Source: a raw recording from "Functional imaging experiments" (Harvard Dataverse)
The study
Two-photon imaging of mushroom body output neurons (MBON03, MBON04 or MBON22) in 27 tethered adult Drosophila, single- or group-housed. Each fly was recorded in five 5-minute trials: alone, before, during, and 1 h and 2 h after a second fly entered the arena.

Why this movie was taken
It is the first, control trial of one female, MBON03, single-housed (inferred from the label "iso"), alone, 10 min after mounting. She is head-fixed on an air-supported ball; there is no timed stimulus and walking is not shown. Neurites of MBON03 (MBON-beta'2mp) express both markers. Three panels of one field: top, green, GCaMP6s (calcium); middle, GCaMP6s dF/F, black (0 or less) through purple and orange to pale yellow (2.5 or more), against each pixel's 20th percentile in this movie, with dim pixels damped; bottom, magenta, tdTomato (structure, calcium-insensitive). Single plane, 0.311 µm/pixel, orientation unknown. 300 frames, 1.00 s apart, each the mean of 8 raw frames, aligned on tdTomato and smoothed; edge pixels exposed by alignment are filled by reflection. Focal drift, deformation and bleaching are uncorrected, so changes shared with tdTomato may not be calcium. The authors excluded the first minute, as a precaution about laser-scanning onset.

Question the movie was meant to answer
What is the baseline activity of MBON03 in a fly with no companion, and does it vary over time or across the neurites?

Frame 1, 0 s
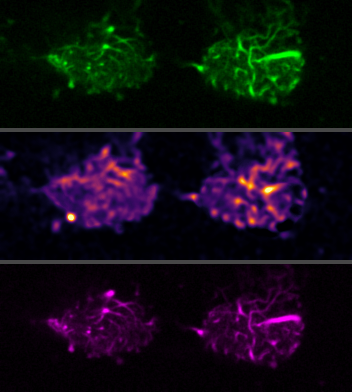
MBON03 is an output neuron of the mushroom body, the fly's centre for associative learning. From other work, its dendrites in the β'2 compartment collect cholinergic input from Kenyon cells, while local dopamine neurons adjust the strength of those synapses; MBON03 itself releases glutamate onto downstream circuits that bias behaviour. The two dense arbors are probably the dendrites of the left and right MBON03 on either side of the midline, with fine twigs fed by thicker branches such as the stout neurite in one arbor. This trial probes ongoing activity without a companion, which could reflect internal state, walking or spontaneous Kenyon cell input.

Calcium appears moderately raised throughout both arbors at the start: GCaMP6s dF/F is above each pixel's low baseline nearly everywhere, so both neurons may be more active now than in their quieter periods. The response to laser-scanning onset is one possible cause, as is early bleaching. The hottest patches are less trustworthy. The isolated spot below one arbor sits on a tdTomato-bright knob, and dark gaps line the far edge of the other arbor, so small shifts in tissue or focus could produce them. Only later frames can separate shared arbor-wide calcium from local movement.

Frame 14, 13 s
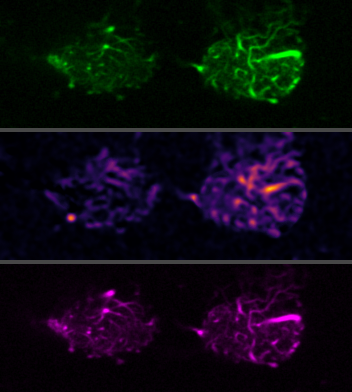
Calcium in both MBON03 arbors probably falls toward baseline after a brief early peak at about 2 s. In the arbor without the stout neurite GCaMP6s drops by roughly 44% between 2 and 13 s while tdTomato loses about 17%, so bleaching and focal loss explain only part of it. The fall is gradual, spread over about 10 s. GCaMP6s usually decays within a few seconds, so this looks more like a waning influence than the tail of one burst. A fading response to scanning onset is a strong candidate, because the fly's other trials also begin high and decline over their first tens of seconds. Waning Kenyon cell drive or intrinsic firing could contribute.

The other arbor still looks moderately raised in dF/F, but relative to tdTomato it falls too, by a little under half as much. The two neurons therefore seem to share this decline at different amplitude, although different tilt or focus on each side could exaggerate the gap.

The brief flare along thick branches at 2–6 s is weaker evidence of calcium. A curved branch beside the stout neurite appears and then disappears in tdTomato as well, so the tissue probably moved through the focal plane. The hot knob fades too, but remains doubtful.

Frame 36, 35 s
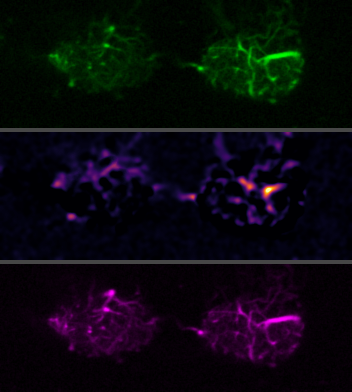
Calcium probably rebounds in one MBON03 and then falls in both. In the arbor without the stout neurite GCaMP6s rises by about a quarter from 13 to 22 s while tdTomato barely changes, and it is still somewhat raised at 28 s in a view close to that at 13 s. The other arbor stays roughly level over the same seconds. Both then decline to a low at 35 s: from 24 s, when tdTomato shows nearly the same branches, GCaMP6s loses 17–19% in each arbor, more than tdTomato loses in either. Weaker Kenyon cell drive or slower intrinsic firing could explain this. A fading response to scanning onset may still contribute, but the rebound shows that neither it nor GCaMP6s bleaching is the only influence.

The brain is also moving through the focal plane: at 17–20 s and again at 35 s a curved branch beside the stout neurite comes into view in tdTomato, while at 31 s the view resembles that at 13 s. Between 13 and 31 s the arbor without the stout neurite loses no more GCaMP6s than tdTomato, so its fainter dF/F there is mostly bleaching.

The intense patches at branch points and on the isolated knob are probably mainly tissue movement, perhaps from the fly's own body movements, rather than local calcium hotspots.

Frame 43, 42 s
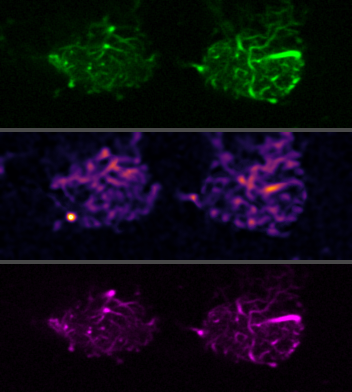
Calcium probably rises again in both MBON03 arbors, so the earlier quiet was a dip rather than a one-way decline. The clearest case is the arbor without the stout neurite: its tdTomato branches keep nearly the same pattern and brightness, while its GCaMP6s brightens and dF/F spreads from the upper branches through most of the fine twigs. The rise builds from about 37 s and is broadest in both arbors at 42 s. This recovery means bleaching or a fading response to scanning onset cannot alone explain the fluctuations, although either may contribute. Shared Kenyon cell drive or a change in the fly's state could raise both neurons together, but walking is not shown.

The stout-neurite arbor is harder to read because its curved branch leaves the focal plane and other twigs sharpen in tdTomato. Its branch-point hotspots fade at 42 s just as the surrounding mesh fills in, which supports reading them largely as movement. The isolated knob flares strongly, but it is too small to rule out a focal shift.

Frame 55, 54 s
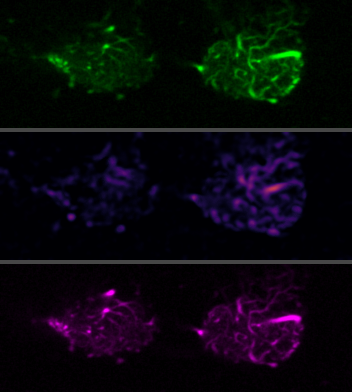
Calcium in both MBON03 arbors probably falls again after about 10 s of raised activity, so the baseline moves up and down rather than resting at one level. Both arbors stay raised until about 49 s. The arbor without the stout neurite then declines gradually, losing roughly 29% of its GCaMP6s by 57 s while tdTomato loses 9%, and its mesh is nearly blank by then. The dimming of its dF/F between 46 and 48 s is no larger than the change in tdTomato and is not good evidence of an early drop. The stout-neurite arbor declines over the same seconds, by about half as much.

The modest fall is the cleaner evidence, because that arbor keeps almost the same branches in tdTomato while GCaMP6s dF/F weakens. The larger fall is partly confounded: puncta at that arbor's outer tip sharpen in tdTomato as the isolated knob dims, so it has shifted in focus. Its fine mesh, however, loses more GCaMP6s than tdTomato.

A decline over about 8 s probably reflects Kenyon cell drive or intrinsic firing waning over several seconds. The two neurons seem to share the fall in time but differ in its size, although uneven tissue movement could exaggerate the difference.

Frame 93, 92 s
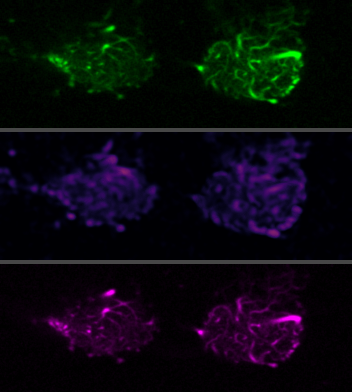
Calcium in the MBON03 arbor without the stout neurite probably rises twice, showing that its baseline keeps fluctuating past the first minute. The arbor sinks further by 60 s, then GCaMP6s dF/F spreads through its fine mesh at 67 s while tdTomato keeps nearly the same branches. It is low again at 79 s and broadly raised at 92 s, when tdTomato again looks much alike, so focus alone is unlikely to explain either rise. A response to scanning onset or steady bleaching cannot readily explain these late recoveries; varying Kenyon cell drive or intrinsic firing is more plausible.

The stout-neurite arbor changes less from 60 to 67 s and rises modestly from 79 to 92 s, so the neurons may share some drive but differ in amplitude. Focus still limits this comparison: at 86 s tdTomato blurs and the curved branch returns, making that moment's hotspots and gaps unreliable.

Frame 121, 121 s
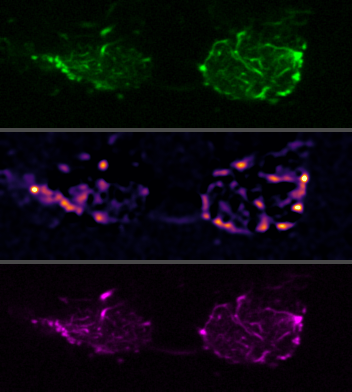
Calcium in the MBON03 arbor without the stout neurite probably falls and then recovers largely on its own. The fall is quick: by 96 s its GCaMP6s is about 20% below the 92 s level while tdTomato is unchanged, and it then recovers patchily. At 106 and 112 s tdTomato shows nearly the same branches, yet GCaMP6s rises by about 16% and dF/F fills this arbor's fine mesh. The stout-neurite arbor hardly changes through these swings. At 92 and 100 s it keeps almost the same level, and from 106 to 112 s it does not rise. This is the best evidence so far that the two neurons can fluctuate separately, perhaps through unequal Kenyon cell input or intrinsic firing, although a small response in the quieter neuron could be hidden and a slight tilt between the sides remains possible.

The strong hotspots at 98 s, and again from 116 to 121 s, are probably movement rather than local calcium. The outer-tip puncta and the curved branch come into view in tdTomato too, as does a thin process between the arbors at 121 s, probably a neurite crossing the midline; MBON-β'2mp is known to arborize on the side opposite its main axon (PMC4273437). Its faint dF/F is therefore not evidence of activity passing between the neurons, and the arbors' calcium level at 121 s cannot be judged.

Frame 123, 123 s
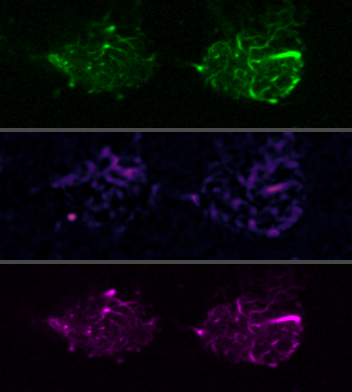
The brain tissue snaps back toward its usual position, which supports reading the hotspots at 116–121 s as mainly movement rather than local calcium in MBON03. They weaken slightly by 122 s, while tdTomato still shows the displaced view, then vanish by 123 s as the stout neurite returns to focus and the outer-tip puncta and midline process leave it. Loss of so many hotspots within about a second, together with the structural change, is abrupt for GCaMP6s, which usually decays over a second or more. The fly's own movement probably shifted the brain, but behaviour is not shown.

With the familiar branches back in view, calcium looks low to modestly raised in both arbors. GCaMP6s dF/F is patchy and highest along the upper branches of the arbor without the stout neurite and on the stout neurite itself, with little in much of the fine mesh. The slight dimming at 122 s could include some calcium decline, but no neuron-wide burst is evident.

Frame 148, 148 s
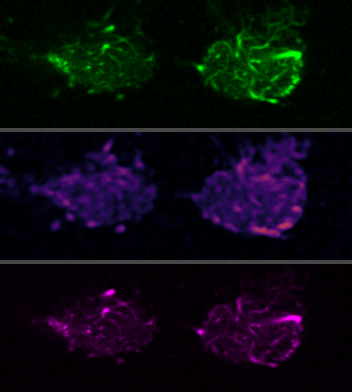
Calcium probably rises twice in both MBON03 neurons in this interval, strongly in one and more weakly in the other the first time. The arbor without the stout neurite is near its low baseline at 127 s. By 131 s GCaMP6s dF/F fills its fine mesh, while the other arbor shows only a small increase. By 133–137 s both meshes are evenly filled: against the similar view at 127 s, GCaMP6s is up about 33% in the first arbor and 19% in the second, with tdTomato slightly down. Both fade to a low by 144 s, then rise together to 148 s, when dF/F is spread fairly evenly through both arbors.

The second rise is supported by 140 against 148 s, where tdTomato keeps nearly the same branches and GCaMP6s gains 22–26% in each arbor. The neurons therefore probably share most of this drive, perhaps from common Kenyon cell input or a change in the fly's state, with different amplitude and possibly a slightly later peak in the stout-neurite arbor.

Both rises begin as the brain shifts, at 128–129 s and at 145 s, when a thin process between the arbors reappears. Movement makes the hotspots in those frames unreliable, but the rises outlast it and persist in familiar views, so activity and the fly's own movement may be linked; behaviour is not shown.

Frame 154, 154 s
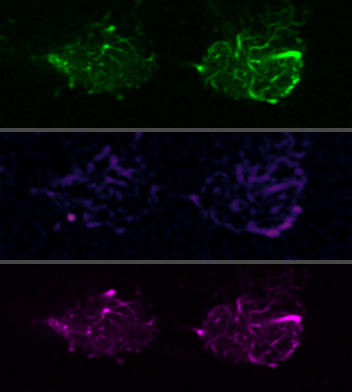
Calcium probably falls in both MBON03 arbors, ending the shared rise seen at 148 s, with the two neurons relaxing at different rates. The arbor without the stout neurite loses most of its mesh-wide GCaMP6s dF/F between 149 and 151 s, whereas the stout-neurite arbor still fills at 150 s and fades more gradually to a low, patchy level by 153–154 s. tdTomato keeps nearly the same branches throughout, and the fall holds within each focal view: 148 against 152 s, and 149 against 154 s.

The faster fall is compatible with GCaMP6s decay after drive stops abruptly. The slower one may mean that Kenyon cell input or intrinsic firing waned more gradually in that neuron, though a larger starting signal could also delay its return. This strengthens the 54 s suggestion of shared rises with unequal falls.

The sharp rim and branch-point hotspots at 152 s last a single frame in an otherwise fading arbor, so they are probably movement, as is the returning isolated knob.

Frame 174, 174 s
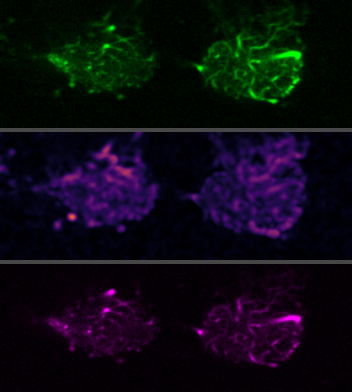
Calcium probably rises twice in both MBON03 neurons, with a smaller rise at 157 s, a quiet spell around 167–169 s and a large shared rise by 174 s. The arbor without the stout neurite changes more each time. At 157 s its GCaMP6s is up about a quarter against 154 s, the other arbor's by 8%, with tdTomato slightly lower in both. From 169 to 173 s, with nearly the same tdTomato branches, GCaMP6s rises by about two thirds in the first arbor and one half in the second, far beyond the small gain in tdTomato. Both begin to rise by 171 s, although the stout-neurite arbor's mesh looks patchy until it fills at 174 s.

A common Kenyon cell drive that recruits the two neurons at different strengths is the simplest explanation, though separate inputs that happen to overlap cannot be excluded. Processes beyond the stout-neurite arbor also brighten, but they come and go with focus and do not show how far activity spreads.

Each rise starts as the brain shifts, at 155 and 170 s, and continues after the tissue returns, so movement of the fly may accompany the activity; behaviour is not shown. At 161–164 s the rim and outer-tip puncta sharpen in tdTomato as well, so movement probably explains those hotspots and obscures how the 157 s rise ended.

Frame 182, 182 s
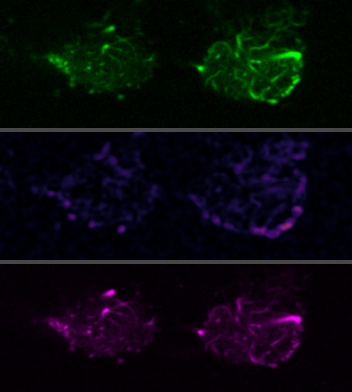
Calcium probably falls in both MBON03 arbors, ending the shared rise seen at 174 s, though it reaches an intermediate level rather than the floor. Mesh-wide GCaMP6s dF/F weakens first in the arbor without the stout neurite, while the other arbor stays filled at 175 s and dims by 177 s. Both look slightly fuller at 178–179 s, then drop further by 181–182 s. The main branches persist in tdTomato, and the fall holds in both focal views: 174 against 179 s, and 177 against 182 s. At 182 s GCaMP6s and dF/F resemble those at 154 s, and both meshes still hold more dF/F than in the quiet spell around 167–169 s.

A decline over about 8 s outlasts the usual GCaMP6s decay after one burst, so drive from Kenyon cells or intrinsic firing probably wanes gradually. The brief refilling could be weak renewed drive, but the isolated knob returns with it, so movement may contribute. The bright rim at 182 s, in otherwise quiet mesh, is probably movement too.

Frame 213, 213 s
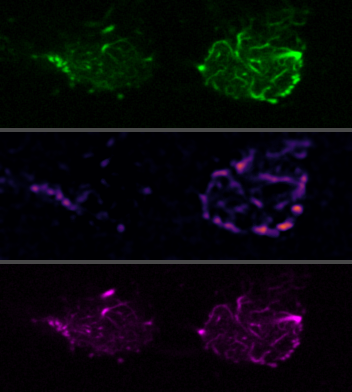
Calcium in the MBON03 arbor without the stout neurite probably rises and falls twice, ending near its lowest level so far. After weak, patchy signal at 187–192 s, GCaMP6s dF/F fills its fine mesh at 197 s, is low at 203 s, fills again at 208 s and is almost gone at 213 s. tdTomato keeps broadly the same branches from 197 to 208 s without matching swings, so calcium best explains those changes. Some fine branches look weaker in tdTomato by 213 s, so focus may deepen the final low.

The stout-neurite arbor's mesh also fills at 197 s and quiets by 203 s, but its later changes are smaller. Shared Kenyon cell drive of unequal strength, or intrinsic firing added on one side, could produce this.

The stout-neurite arbor's rim and the other arbor's outer-tip puncta stay raised from 197 s even when the mesh is quiet. With the rim and curved branch sharper in tdTomato, this probably reflects a lasting focal shift rather than sustained local calcium.

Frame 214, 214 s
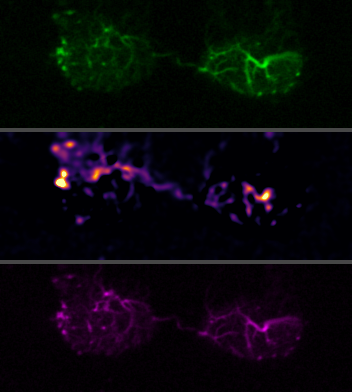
The brain tissue probably lurches to a different focal depth within about a second, and this dominates the change in MBON03 rather than a burst of calcium. tdTomato reorganizes along with GCaMP6s: the stout neurite now joins a forked branch, the thicker upper branches of the other arbor appear, and a thin process again runs between the two arbors, much as described at 121 s. The fly's own movement is a likely cause, but behaviour is not shown.

The strongest dF/F falls on these newly exposed branches and on the outer-tip puncta, so it probably reflects structures entering pixels that are usually dim. The signal along the midline process has the same explanation and is not evidence of activity spreading between the neurons. Neither arbor fills across its fine mesh, which gives no sign of a neuron-wide rise, but the near-silent patches could equally be tissue that left the plane. Whether calcium stayed as low as at 213 s therefore remains unknown until a familiar view returns.

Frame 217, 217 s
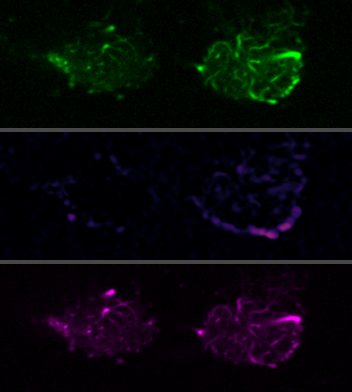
The MBON03 arbor without the stout neurite is quiet once the brain tissue returns close to its usual focal depth, which answers the question left open at 214 s for that neuron; the other sits at an intermediate level. The displaced view persists at 215 s, already slightly altered, then gives way by 216 s: in tdTomato the forked branch and midline process disappear and the unforked stout neurite returns. The hotspots vanish with that change, supporting movement as their main source.

In the arbor without the stout neurite, GCaMP6s dF/F is almost absent from the fine mesh at 216–217 s. Against 207 s, when tdTomato showed nearly the same branches, its GCaMP6s is 37% lower. GCaMP6s decays over a second or more, so a strong neuron-wide burst during the lurch should have left some residue; a weak, brief response could still have been missed. Whatever moved the brain at this moment therefore probably did not strongly drive this MBON03.

The stout-neurite arbor has lost only about 8% of its GCaMP6s since 207 s and keeps slightly more dF/F. Its rim brightens by 217 s, but the rim is prominent in tdTomato too, so a small focal shift is the likelier cause.

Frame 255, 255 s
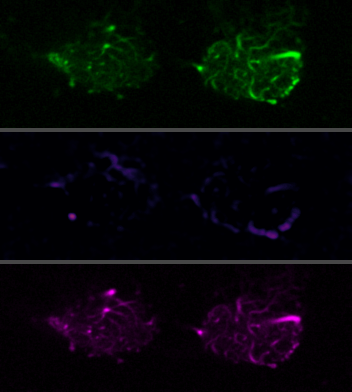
Calcium probably rises in both MBON03 neurons by 227–228 s, then declines slowly and unevenly to near baseline at 255 s. At 217 and 228 s tdTomato shows nearly the same branches and brightness, yet GCaMP6s gains about 35% in the arbor without the stout neurite and 11% in the other, and dF/F spreads through both fine meshes. Both have already slipped by 230 s. A second, smaller rise is likely around 240 s, when the first arbor's mesh refills after thinning at 234 s. From 244 to 255 s GCaMP6s falls by 15–18% in both, more than tdTomato, and the first arbor's mesh ends almost blank. Waning Kenyon cell drive or intrinsic firing, in one long decline or as repeated smaller rises, could look like this. Bleaching may deepen the late low, though the recoveries show it is not the only influence.

The first rise begins as the brain shifts at 223 s, when the forked branch appears, and it persists after the familiar view returns. The pairing of a shift with a rise recurs here after its absence at 214 s, though the fly's behaviour is not shown. At 236 and 249 s a different shift brings the curved branch and sharp outer-tip puncta into view. These moments' hotspots are therefore probably movement, as are the residual knob and upper-branch signals at 255 s.

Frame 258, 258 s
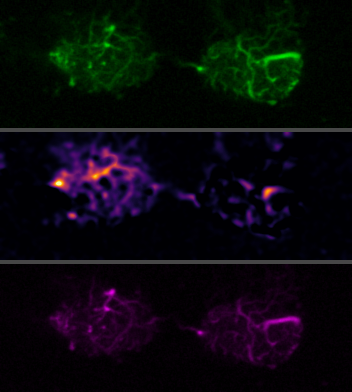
Calcium probably rises within about 2 s in both MBON03 neurons, strongly in the arbor without the stout neurite and weakly in the other. The best evidence is 255 against 257 s: tdTomato shows nearly the same branches, yet in the first arbor GCaMP6s increases by about half and dF/F goes from almost absent to spread fairly evenly through the fine mesh. The stout-neurite arbor gains about 21% against 6% in tdTomato, seen as a faint mesh signal apart from its unreliable rim. A rise of unequal size fits a shared Kenyon cell drive or state change that recruits the two neurons differently, and recovery from such a late low argues against bleaching as its main cause.

The brain also moves, partly at 256 s and fully at 258 s, when the forked branch and midline process appear in tdTomato. The hottest outer tip, upper branches and fork are therefore probably displacement. In the similar view at 214 s, however, the mesh did not fill as it does now, so calcium probably remains raised. Movement and rise coincide here, as they did at 129, 145, 155, 170 and 223 s but not at 214 s. The repetition suggests that the fly's movement and MBON03 activity often go together, without showing which drives which.

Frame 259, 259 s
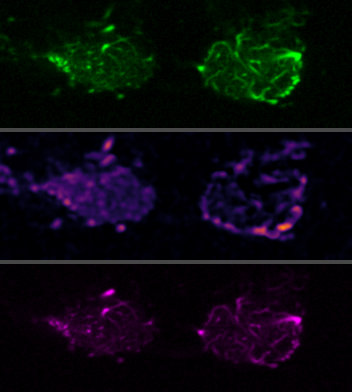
Both MBON03 neurons probably keep their calcium raised while the brain shifts again, not back to the usual view but toward one more like those with the curved branch. In tdTomato the fork and midline process vanish, while the outer-tip puncta and the other arbor's rim sharpen. The intense upper-branch and outer-tip signals of 258 s collapse within a second, too abruptly for GCaMP6s decay alone, which supports reading them as displacement.

What survives is the more informative signal: in the arbor without the stout neurite, GCaMP6s dF/F covers the fine mesh almost evenly, with no matching brightening of its mesh in tdTomato. That resembles the spread at 257 s and suggests one rise lasting at least 2 s, through sustained Kenyon cell drive, intrinsic firing or slow indicator decay.

The stout-neurite arbor's mesh is now faintly filled as well. Its GCaMP6s has gained about 16% since 257 s against 7% in tdTomato, so it probably joins the rise at lower amplitude, although the change of view makes its size uncertain. Its hot rim is probably movement, as are the isolated spots around both arbors, some of which are barely visible in tdTomato.

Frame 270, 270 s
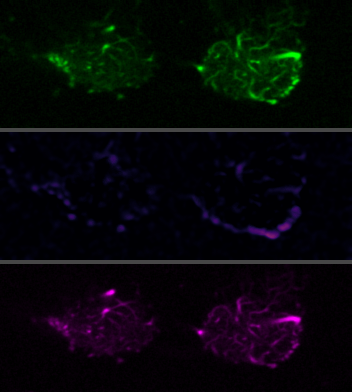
Calcium probably falls back to near its low baseline in both MBON03 neurons, ending the rise that began around 257 s. The cleanest evidence is 257 against 270 s, where tdTomato keeps nearly the same branches and brightness: GCaMP6s is about 28% lower in the arbor without the stout neurite and 10% lower in the other. Much of the early fall happens between 261 and 263 s, when dF/F thins across the first arbor's fine mesh. A fall beginning over a few seconds fits GCaMP6s decay after Kenyon cell drive or intrinsic firing weakens, with some residual drive afterwards.

The stout-neurite arbor also shows faint, widespread mesh signal at 261 s that weakens by 263 s, so the two neurons share this fall as they shared the rise, at different amplitude.

From 265 to 268 s the outer-tip puncta and opposite rim flare while the meshes stay sparse. These hotspots stay almost constant, then collapse by 270 s as the tissue shifts again, supporting displacement. At 270 s both meshes are nearly silent, close to their 255 s level; bleaching may deepen this low, and the remaining rim signal is doubtful.

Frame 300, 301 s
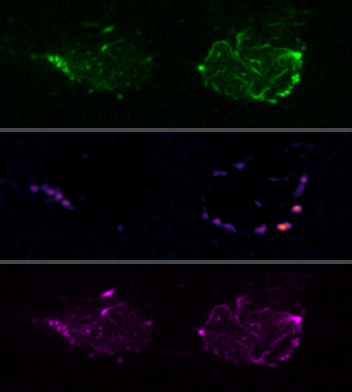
Calcium in the arbor without the stout neurite probably steps down once more, by about 283 s, and both MBON03 neurons then stay quiet to the end of the trial. In this arbor GCaMP6s falls by roughly a fifth between 276 and 284 s while tdTomato hardly changes, so bleaching alone is unlikely; the other arbor falls less. At 280, 291 and 301 s tdTomato shows nearly the same view, and GCaMP6s dF/F is almost absent from both fine meshes, although a brief rise could have been missed. Over those last 20 s GCaMP6s and tdTomato weaken by only slightly different amounts, so bleaching can account for much of the remaining drift. Because both markers have bleached by almost half since the start, the lowest dF/F here need not mean calcium below the lows near 35 and 62 s. The outer-tip and rim hotspots are probably displacement.

Near 271 s and again at 296 s the brain lurches toward the view with the fork and midline process. The meshes stay sparse, unlike at 258 s, so movement does not always accompany a rise.

Across this one trial, MBON03's baseline probably fluctuates over seconds to tens of seconds, mostly in both neurons together and about twice as strongly in the one without the stout neurite. Shared Kenyon cell drive or a changing fly state, with unequal gain, could explain this. Different parts of each arbor rise and fall together; finer differences between neurites remain unresolved.

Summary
MBON03 carries mushroom body output. From other work, its β'2 dendrites collect Kenyon cell input under dopamine modulation, and it releases glutamate onto circuits that bias behaviour. The two arbors here are probably those of the left and right neurons. Calcium appeared raised in both at 0–2 s, then fell, probably in large part as a fading response to scanning onset, since the same fly's other trials start in a similar way. One arbor rebounded near 22 s, both were low at 35 s, and both recovered by 42 s. Calcium then probably rose and fell repeatedly, around 67, 92, 112, 131–137, 148, 157, 174, 197, 207, 228, 240 and 257 s. The arbor without the stout neurite swung about twice as far. The other usually followed at the same time; 112 s is the clearest exception. Falls took seconds, compatible with GCaMP6s decay, waning Kenyon cell drive or waning intrinsic firing. After about 283 s both meshes stayed quiet. The brain also lurched through the focal plane many times, creating hotspots that were probably not calcium.

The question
The movie answers this in large part. MBON03's baseline is probably not constant in this lone fly: it fluctuates over seconds to tens of seconds. The pairs 169 and 173 s, and 217 and 228 s, show it best: tdTomato keeps nearly the same branches, while GCaMP6s rises by 66% and then 35% in one arbor and by 49% and then 11% in the other. Late recoveries argue against bleaching alone, although both markers lose almost half their brightness, so dF/F overstates the early level and understates the late one. Relative to tdTomato the two arbors correlate at about 0.85 with no lag. They differ mainly in amplitude, which could reflect drive, indicator level or out-of-focus background. Large sectors of each arbor fluctuate together (correlations of 0.87 to 0.97), so the signal looks neuron-wide; finer differences between neurites are unresolved, since hotspots usually follow tissue shifts. Absolute baseline remains unknown, as does any effect of isolation.

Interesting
1. The left and right MBON03s fluctuate largely together but with unequal size, and sometimes one changes almost alone (112 s). Shared Kenyon cell drive or a brain-wide state could set the common part, and hemisphere-specific input, dopamine tone or excitability the rest. My confidence is high for the shared part and low to moderate for the private part, because uneven focus could mimic it. Fast volumetric imaging of both arbors with tdTomato correction, with and without Kenyon cell silencing, would test it.

2. Rises recur irregularly, roughly every 10–26 s from about 40 s until 257 s, without a clear rhythm, then stop. This might reflect behavioural bouts, a slow state change or intrinsic firing. The late quiet may be unremarkable, since another trial of this fly contains a quiet spell of about 50 s before rises resume. Confidence in recurrence is moderate to high. Longer motion-corrected recordings with ball tracking, plus patch-clamp recording, could find the source.

3. Rises often begin as the brain jumps toward one displaced view: about eight of eleven jumps (61–65, 86, 129, 145, 155, 170, 223 and 256–258 s) came with a rise, more than expected by chance, while 214, 271 and 296–299 s did not. The rises persist after the familiar view returns, so they are not only focus. The fly's movement may therefore accompany MBON03 activity; in other work, brain-wide activity, including that of mushroom body dopamine neurons, tracks walking (PMC10168698). Confidence is moderate for the coincidence and low for its cause, and a residual focus effect remains possible. Synchronised video of legs, proboscis and abdomen, with calcium aligned to each movement, would test it.

